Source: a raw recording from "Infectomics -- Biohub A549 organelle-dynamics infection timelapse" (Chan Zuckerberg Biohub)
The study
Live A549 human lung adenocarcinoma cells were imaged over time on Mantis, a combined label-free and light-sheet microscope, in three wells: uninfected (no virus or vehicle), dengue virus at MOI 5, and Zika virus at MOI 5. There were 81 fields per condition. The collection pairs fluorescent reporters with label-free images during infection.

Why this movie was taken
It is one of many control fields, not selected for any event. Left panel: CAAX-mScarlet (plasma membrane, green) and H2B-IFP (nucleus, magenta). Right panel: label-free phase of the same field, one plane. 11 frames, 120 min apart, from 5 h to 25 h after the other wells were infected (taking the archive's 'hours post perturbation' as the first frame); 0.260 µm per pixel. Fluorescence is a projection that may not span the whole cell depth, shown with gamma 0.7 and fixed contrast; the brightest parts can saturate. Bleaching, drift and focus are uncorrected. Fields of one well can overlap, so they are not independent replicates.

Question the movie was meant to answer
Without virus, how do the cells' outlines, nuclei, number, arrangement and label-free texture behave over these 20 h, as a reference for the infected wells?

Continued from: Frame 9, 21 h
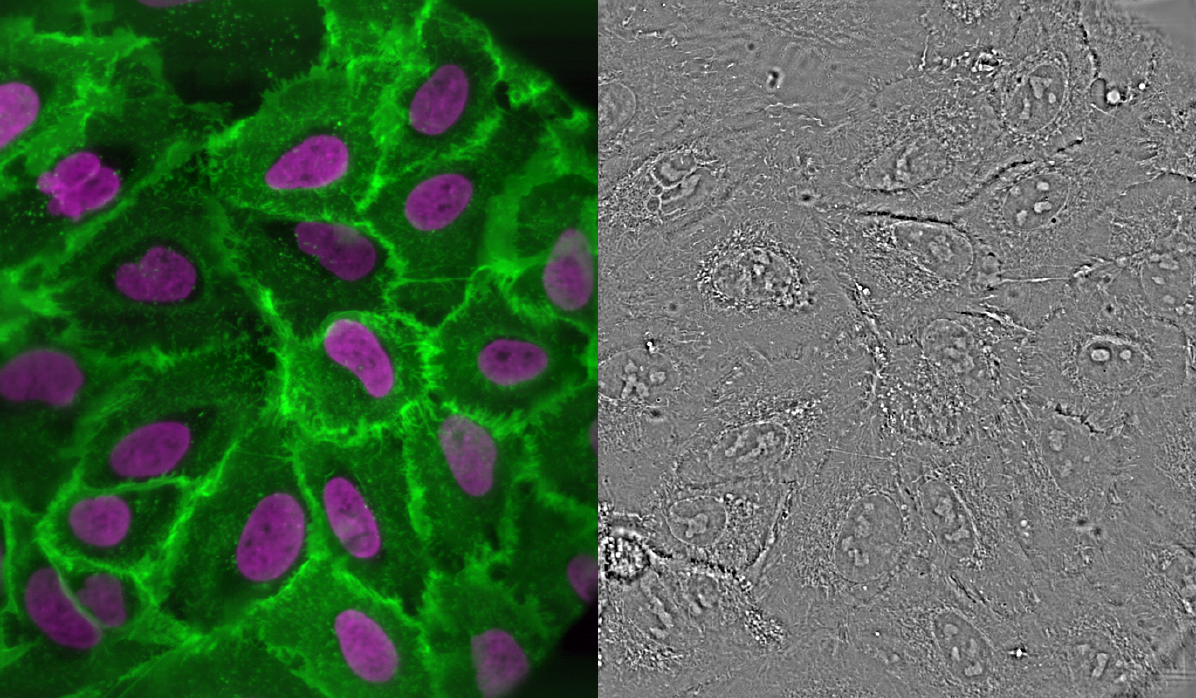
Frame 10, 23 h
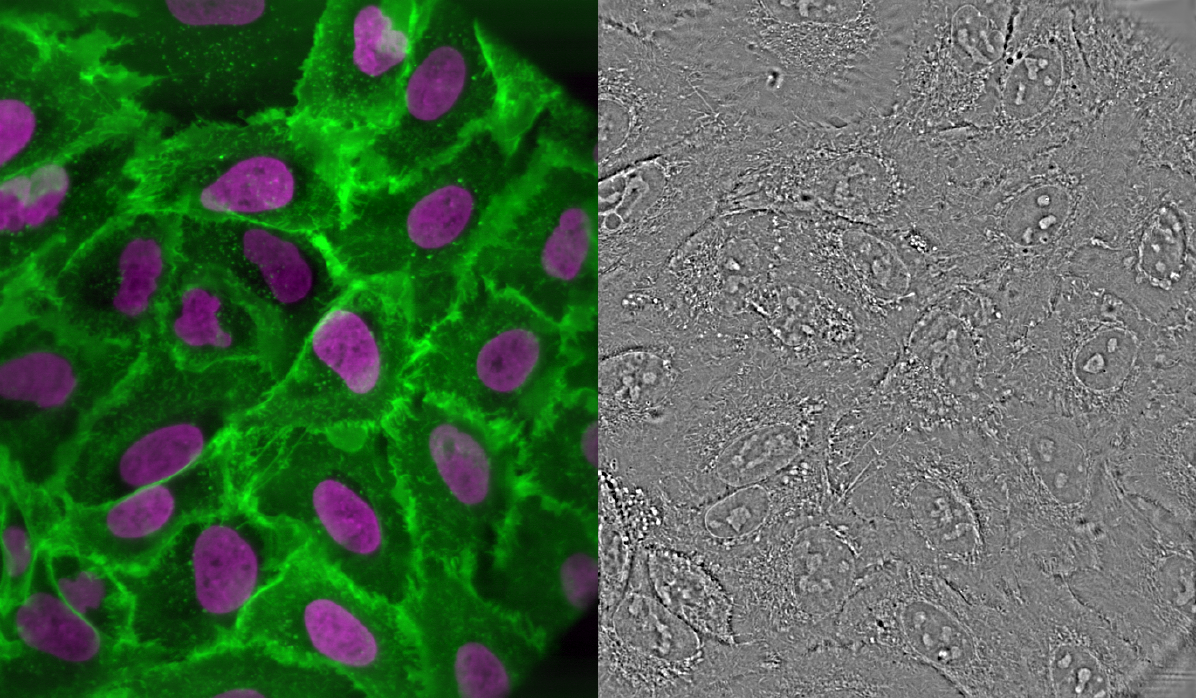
The left cell, which has carried a notched nucleus beside a granular pocket since early in the movie, has most likely divided within this interval. Its single nucleus is replaced by two smaller, similarly dim H2B nuclei (about 200 and 175 µm², against 240 before) with CAAX-marked membrane between them, and no neighbouring nucleus is missing to account for the extra one. Neither condensed chromosomes nor a furrow was caught, so this is inferred. One nucleus is waisted and the other lobed with a small bud. Recently re-formed envelopes can look like this, but a segregation error is also possible.

The sheet around them is still being pulled and reshaped. The once-blebbing cell, now central, has replaced its bristly left margin with a taut, oblique border, and its bent nucleus has relaxed to an oval, so that bending was reversible too. Below it, stretched CAAX filaments probably mark membranes separating. The taut strand at the right is gone, as expected for a transient fibre.

At lower left, the rounded cell at the edge has given way to elongated cells with a narrow nucleus, which favours respreading, though its identity is uncertain. The small, faint, lobed nucleus is still there, in a spread but beaded cell beside its large neighbour. Farther up, two nuclei have been pressed against a taut CAAX border from either side. The multilobed cell has moved to the left edge, nucleus intact.

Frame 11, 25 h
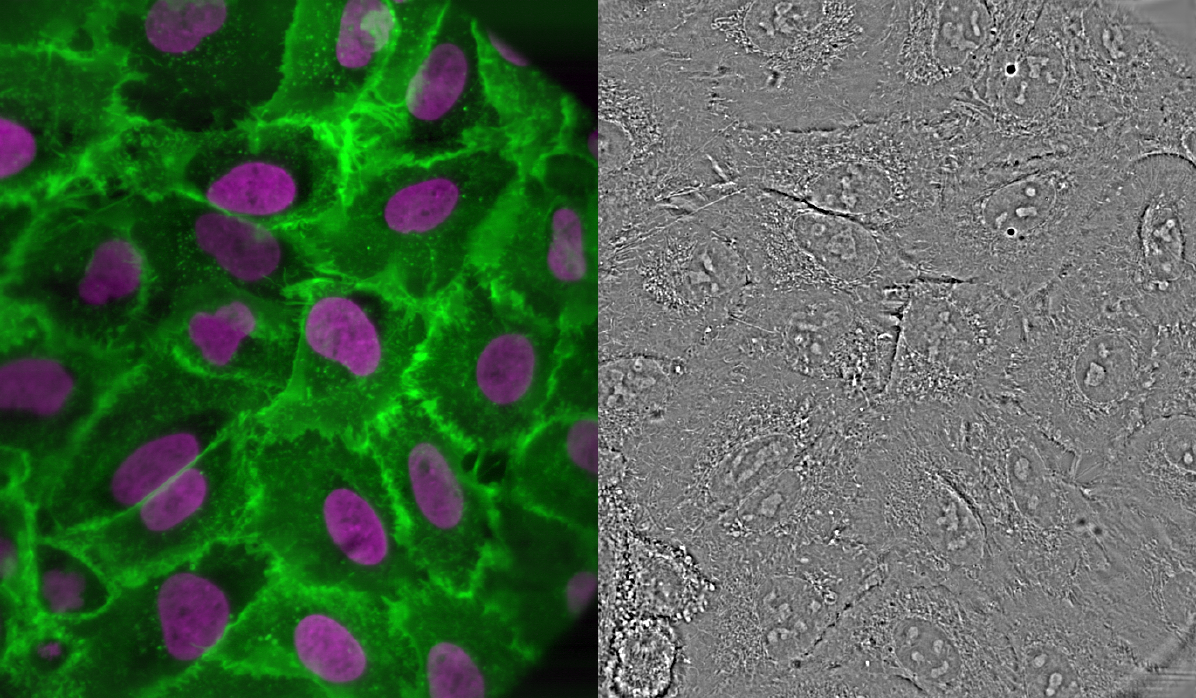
The left cell's two probable daughters stay spread and intact, and their nuclei have enlarged to about 215 µm² each but only partly rounded up. The left nucleus has lost its waist and keeps a small lobe, while the other is three-lobed beneath CAAX-rich membrane. Enlargement and partial smoothing fit nuclei recovering after mitosis, yet the bottom cell's daughters already looked smoother within one interval, so missegregation or mechanical deformation remains possible.

Neighbours are being pressed together without merging. A dim nucleus above these daughters has moved against the upper cell's nucleus, and the two lower-left nuclei flanking a CAAX border have come closer along it as it straightened, suggesting a membrane boundary under tension. The multilobed nucleus is no longer visible, probably because its cell crawled out of the field.

At the lower-left edge, a second cell has rounded into a tall, refractile, beaded body with only a tiny patch of H2B. The large nucleus that lay there at 23 h is no longer visible, so that neighbour may be the cell that rounded, with most chromatin outside the projection; mitotic entry and early death remain unresolved. The older small, faint, ragged nucleus lies just above it in its own beaded cell.

Over 20 h, this uninfected field became a nearly continuous sheet of roughly 25 nuclei, through spreading, division and movement across its edges. Rounding, reversible blebbing and irregular nuclei therefore cannot by themselves indicate infection.

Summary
These A549 cells turn a loose network into a sheet by combining crawling, contact remodelling and division. At 5 h about 17 interphase nuclei surround open substrate. From 7 to 15 h neighbours spread into the gaps and build CAAX-rich contacts, and the last enclosed hole shrinks from roughly 580 to 235 µm² between 13 and 15 h, narrows to a slit at 17 h and closes by 19 h. Two divisions are well supported: cytokinesis at 7 h gives two flattened daughters by 9 h, and condensed chromosomes at 17 h give two interphase nuclei by 19 h. A third, at 23 h, is inferred from nuclear number. Dividing cells pull in and then respread, probably along retained retraction fibres.

Closure does not stop movement. From 19 to 25 h protrusions reverse, contacts stretch and nuclei bend and relax. One heavily blebbed cell, already beaded at 5 h, stays so to 13 h and recovers by 15 h. By 25 h about 25 nuclei occupy a nearly continuous sheet, through division and movement across the field edges.

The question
The movie answers partly. Outlines change from bristly free margins (5 h) to jagged shared borders (19–25 h). Nuclei are mostly smooth, with visible nucleoli, but notches, lobes and mitosis occur. Nuclear count rises from about 17 to 25, though migration and drift prevent a growth rate. Label-free texture within cells does not change in one direction: it is coarse at 5 h, flattest at about 13–19 h as cells spread, and coarser again by 23–25 h in the crowded sheet. Another field of this well follows the same course, while one that starts nearly closed only coarsens. Crowding is a probable cause, though focus could contribute. Death is not established in any cell. At lower left, a small, faint H2B nucleus of about 90–100 µm², against a typical 225 µm², appears when its cell rounds at 17 h, and a nucleus of that kind is still there at 25 h without a resolved division; a second cell rounds beside it at 25 h. Both fates are unresolved. One field sampled every two hours shows possible control behaviours, not their frequencies, and cannot show infection effects.

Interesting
1. One cell keeps a multilobed nucleus with small buds from 9 to 23 h while migrating. It may have survived missegregation, with some buds being micronuclei. I am confident of the shape and persistence, not the cause. Lamin and centromere labels with longer lineage tracking would test this.

2. A cell that is heavily blebbed for at least eight hours (5–13 h) flattens within the next two. This suggests reversible cortical contraction or poor adhesion rather than death. Recovery is well supported; the mechanism is a guess. Image F-actin, myosin II and a caspase reporter at minute intervals, then inhibit ROCK.

3. One cell's nucleus is notched beside a CAAX-poor pocket from 5 to 15 h, with granules packed there most clearly at 13–15 h. The notch becomes shallower at 17 h and deepens again by 21 h; the same cell then probably divides, giving two lobed nuclei. Organelles around the centrosome may indent the nucleus during migration. The association is moderately certain in this cell, causation weak, and any link between the notch and the daughters' lobes is a guess. Label centrosome, Golgi and lysosomes, track notch and pocket in three dimensions through mitosis, and perturb microtubules or dynein. Dengue and Zika remodel perinuclear membranes, so this control variation matters.

